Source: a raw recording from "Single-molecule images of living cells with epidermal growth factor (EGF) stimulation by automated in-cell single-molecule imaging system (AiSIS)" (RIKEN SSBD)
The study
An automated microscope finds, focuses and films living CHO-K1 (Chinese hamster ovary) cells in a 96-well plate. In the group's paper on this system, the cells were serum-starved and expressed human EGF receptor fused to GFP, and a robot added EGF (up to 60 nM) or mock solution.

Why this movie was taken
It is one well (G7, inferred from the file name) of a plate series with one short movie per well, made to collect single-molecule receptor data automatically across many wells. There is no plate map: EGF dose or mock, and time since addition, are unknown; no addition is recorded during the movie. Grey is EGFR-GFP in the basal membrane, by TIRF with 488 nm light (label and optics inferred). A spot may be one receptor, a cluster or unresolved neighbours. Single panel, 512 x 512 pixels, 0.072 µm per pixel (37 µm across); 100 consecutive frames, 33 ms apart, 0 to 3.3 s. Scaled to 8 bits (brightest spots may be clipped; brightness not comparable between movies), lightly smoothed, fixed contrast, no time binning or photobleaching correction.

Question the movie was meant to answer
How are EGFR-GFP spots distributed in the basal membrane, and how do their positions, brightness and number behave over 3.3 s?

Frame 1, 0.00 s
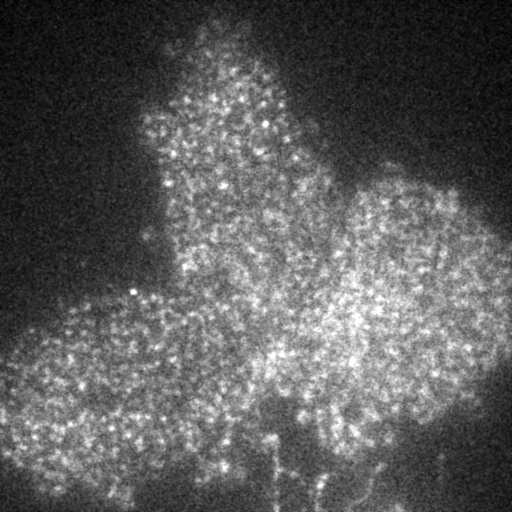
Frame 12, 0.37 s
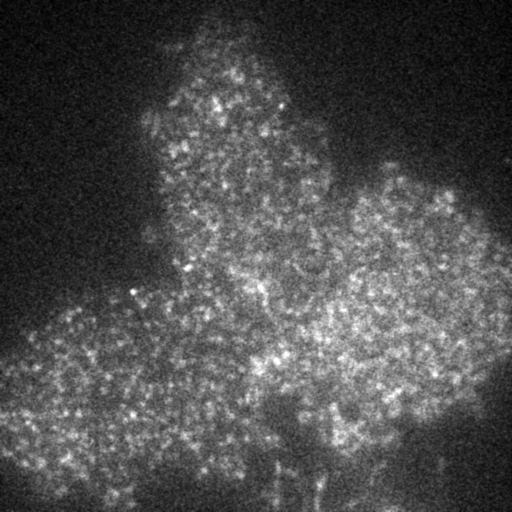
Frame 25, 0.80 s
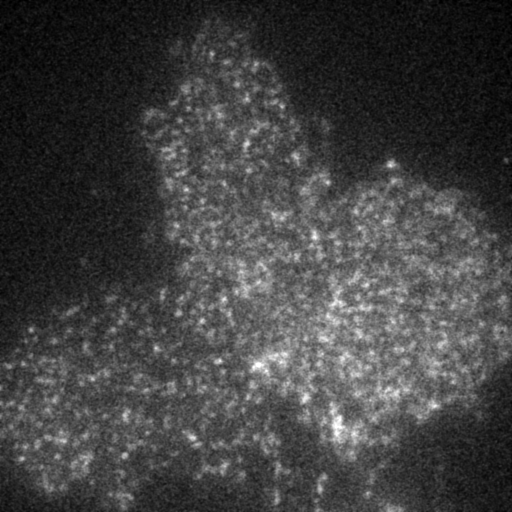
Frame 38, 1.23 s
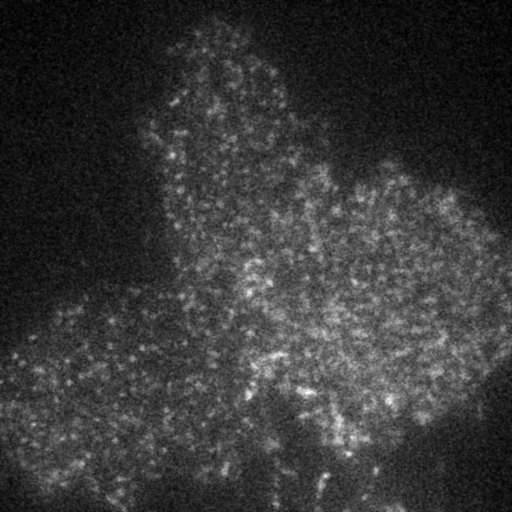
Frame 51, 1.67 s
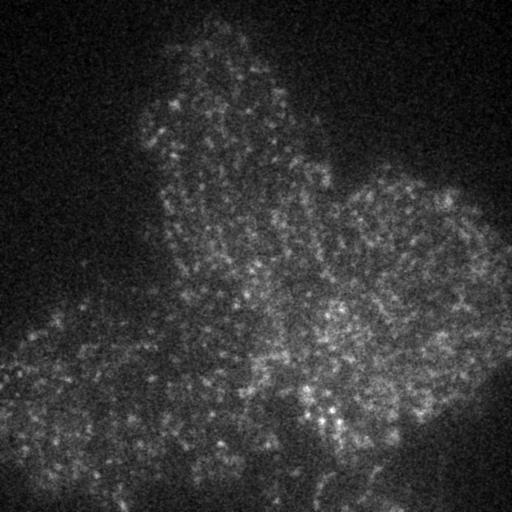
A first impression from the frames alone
Two fixed points hold their EGFR brightness while the surrounding membrane loses most of its signal. Seen: spots recur at two points about 1.1 µm apart and end about as bright as they began, while the broad cell's interior falls to about 37%. Inference: a closed cluster under the same excitation should bleach with its surroundings, so the sites probably keep capturing unbleached receptors, or lie where fresh receptors enter the basal membrane. Known: EGFR pauses in coated pits with or without ligand, so the persistence does not show that EGF is bound. A fold settling toward the glass could mimic the effect.

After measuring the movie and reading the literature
Cell-edge patch resists fading; not two points
In one patch about 3 micrometres wide, on the edge of one cell in one movie, glowing growth-factor receptors kept most of their brightness for 3 seconds while the rest of the cell faded; the patch holds at least four recurring spots and a persistent haze between them, and its cause (a membrane fold, an inflow of unbleached receptors or trapping sites) was not tested.

The deciding tests for cause could not be run: there is no membrane dye, coated-pit or adhesion marker, known EGF state or second movie. What follows is one patch, on one of three cells, in one movie.

Under continuous 488 nm light the cells bleach to about 30% of their starting signal. One place on the broad cell's lower margin does not follow. The first reader saw two fixed points that hold their brightness. The retention is real; the description is too narrow. At least four sites lie within 2 µm, ending at 0.92 to 1.31 of their start. They fluctuate: one fades and then doubles, another empties and refills. The patch as a whole declines, then rises from 102 to 116 between frames 61 and 90, while the interior keeps falling. Bleaching cannot raise signal, so GFP arrived, recovered from a dark state or moved into brighter light.

Between the sites, with spots masked out, signal keeps 0.79-0.83 under four masking settings, against 0.43-0.44 for the field; at most 1 of 132 grid boxes matches it. The unit is therefore a patch about 3 µm wide. Against a simple fold rising toward the glass, this haze does not brighten: it falls from 110 to about 83 and levels off.

Immobility alone is not enough: seven stationary spots elsewhere all faded, to 0.33-0.54. But persistent occupancy is not special either: of eight sites occupied both early and late, two are in the patch. Survivor bias contributes, since spot amplitude stays constant as numbers fall from 264 to 42, yet patch spot count holds at 3.75 to 4.35 while the field drops from 238 to 44. Choosing the place afterwards, smoothing and slight clipping could exaggerate the effect; drift and repeated frames could not have made it.

I favour a fold, ruffle or stacked edge, about 40%, on patch size and ridge-like shapes. The sites do not fluctuate together, which weakens it. Inflow of unbleached receptors follows at 28%; generic edge diffusion is too weak. Capture sites, about 15%, fit occupancy above 80% at two sites but not the haze. Weaker local light fits the haze but not the rises.

The passages read of the group's paper concern mobility and oligomer size. The nearest known work is ligand-independent EGFR immobilisation in coated pits (PMC4648588); false clustering by topography is also known (PMC11217499). What remains new is a single unexplained patch.

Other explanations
1. Unbleached receptors entering from a poorly lit reservoir (upper face, contact face, vesicles) without trapping, about 28%. For: patch signal rises from 102 to 116 in frames 61-90; the margin and cell-cell seam also retain more (a check map). Against: free edge keeps 0.44-0.47 versus 0.41 inside, so generic edge diffusion is too weak.
2. Fixed capture sites (coated pits, adhesions, tetraspanin domains), about 15%, perhaps with the above. For: P2 and P3 are occupied in 82% and 85% of frames, with drops and returns in place. Against: point capture does not explain the haze; 6 of the 8 sites occupied early and late lie outside the patch.
3. Weaker local excitation, hence slower bleaching, about 10%. For: explains a floor that falls slowly without rising. Against: cannot make P1 or the patch mean rise.
4. Selection plus single-molecule quantisation, about 5%. For: field-wide spot amplitude barely changes (9.8 to 9.3) while spots thin from 264 to 42 per frame, so surviving spots look unbleached; late-picked spots elsewhere also end near their early value. Against: unselected patch signal and spot counts are also retained.
5. Display, drift or splicing, about 2%: drift under 0.4 px, fixed contrast, no duplicate frames.

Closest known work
Nearest, PMC4648588 (opened, passages): EGFR alternates between free, confined and immobile states and aggregates in coated pits without needing ligand. Same: fixed sites with arrivals and departures. Differs: no micron-wide bleach-resistant patch. Its S3 Movie note warns that bleaching removes background and makes clusters look brighter; here raw brightness also rises. Left as new: only the one patch with retained spots and haze, cause unknown.
PMC11217499 (opened, passages): membrane topography makes evenly spread molecules look clustered, also around edges; a membrane marker separates the cases. Differs: CD59 and transferrin receptor, localisation microscopy, no bleaching.
PMC10170156 (opened, passages): unliganded EGFR confined in tetraspanin nanodomains. Differs: no bleaching retention.
PMC6076334 (opened, passages): group's paper, see above.
PMC6650801 (not opened, abstract opening only): FRAP and FCS of EGFR-eGFP in CHO; mobility, not local refill.

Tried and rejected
Generic free-edge refill: retention depends little on edge distance (0.47 to 0.41). First edge mask filled the gap between cells; replaced in a check. Spot detector with a falling local threshold gave rising counts, 259 to 435; replaced by a fixed threshold. Margin retraction: inconsistent row estimates, not used. Spots and floor moving together: weakened once the floor excluded the sites (r 0.19-0.26), so my earlier argument that haze and spots gain together is withdrawn. One common height change for all sites: not supported.

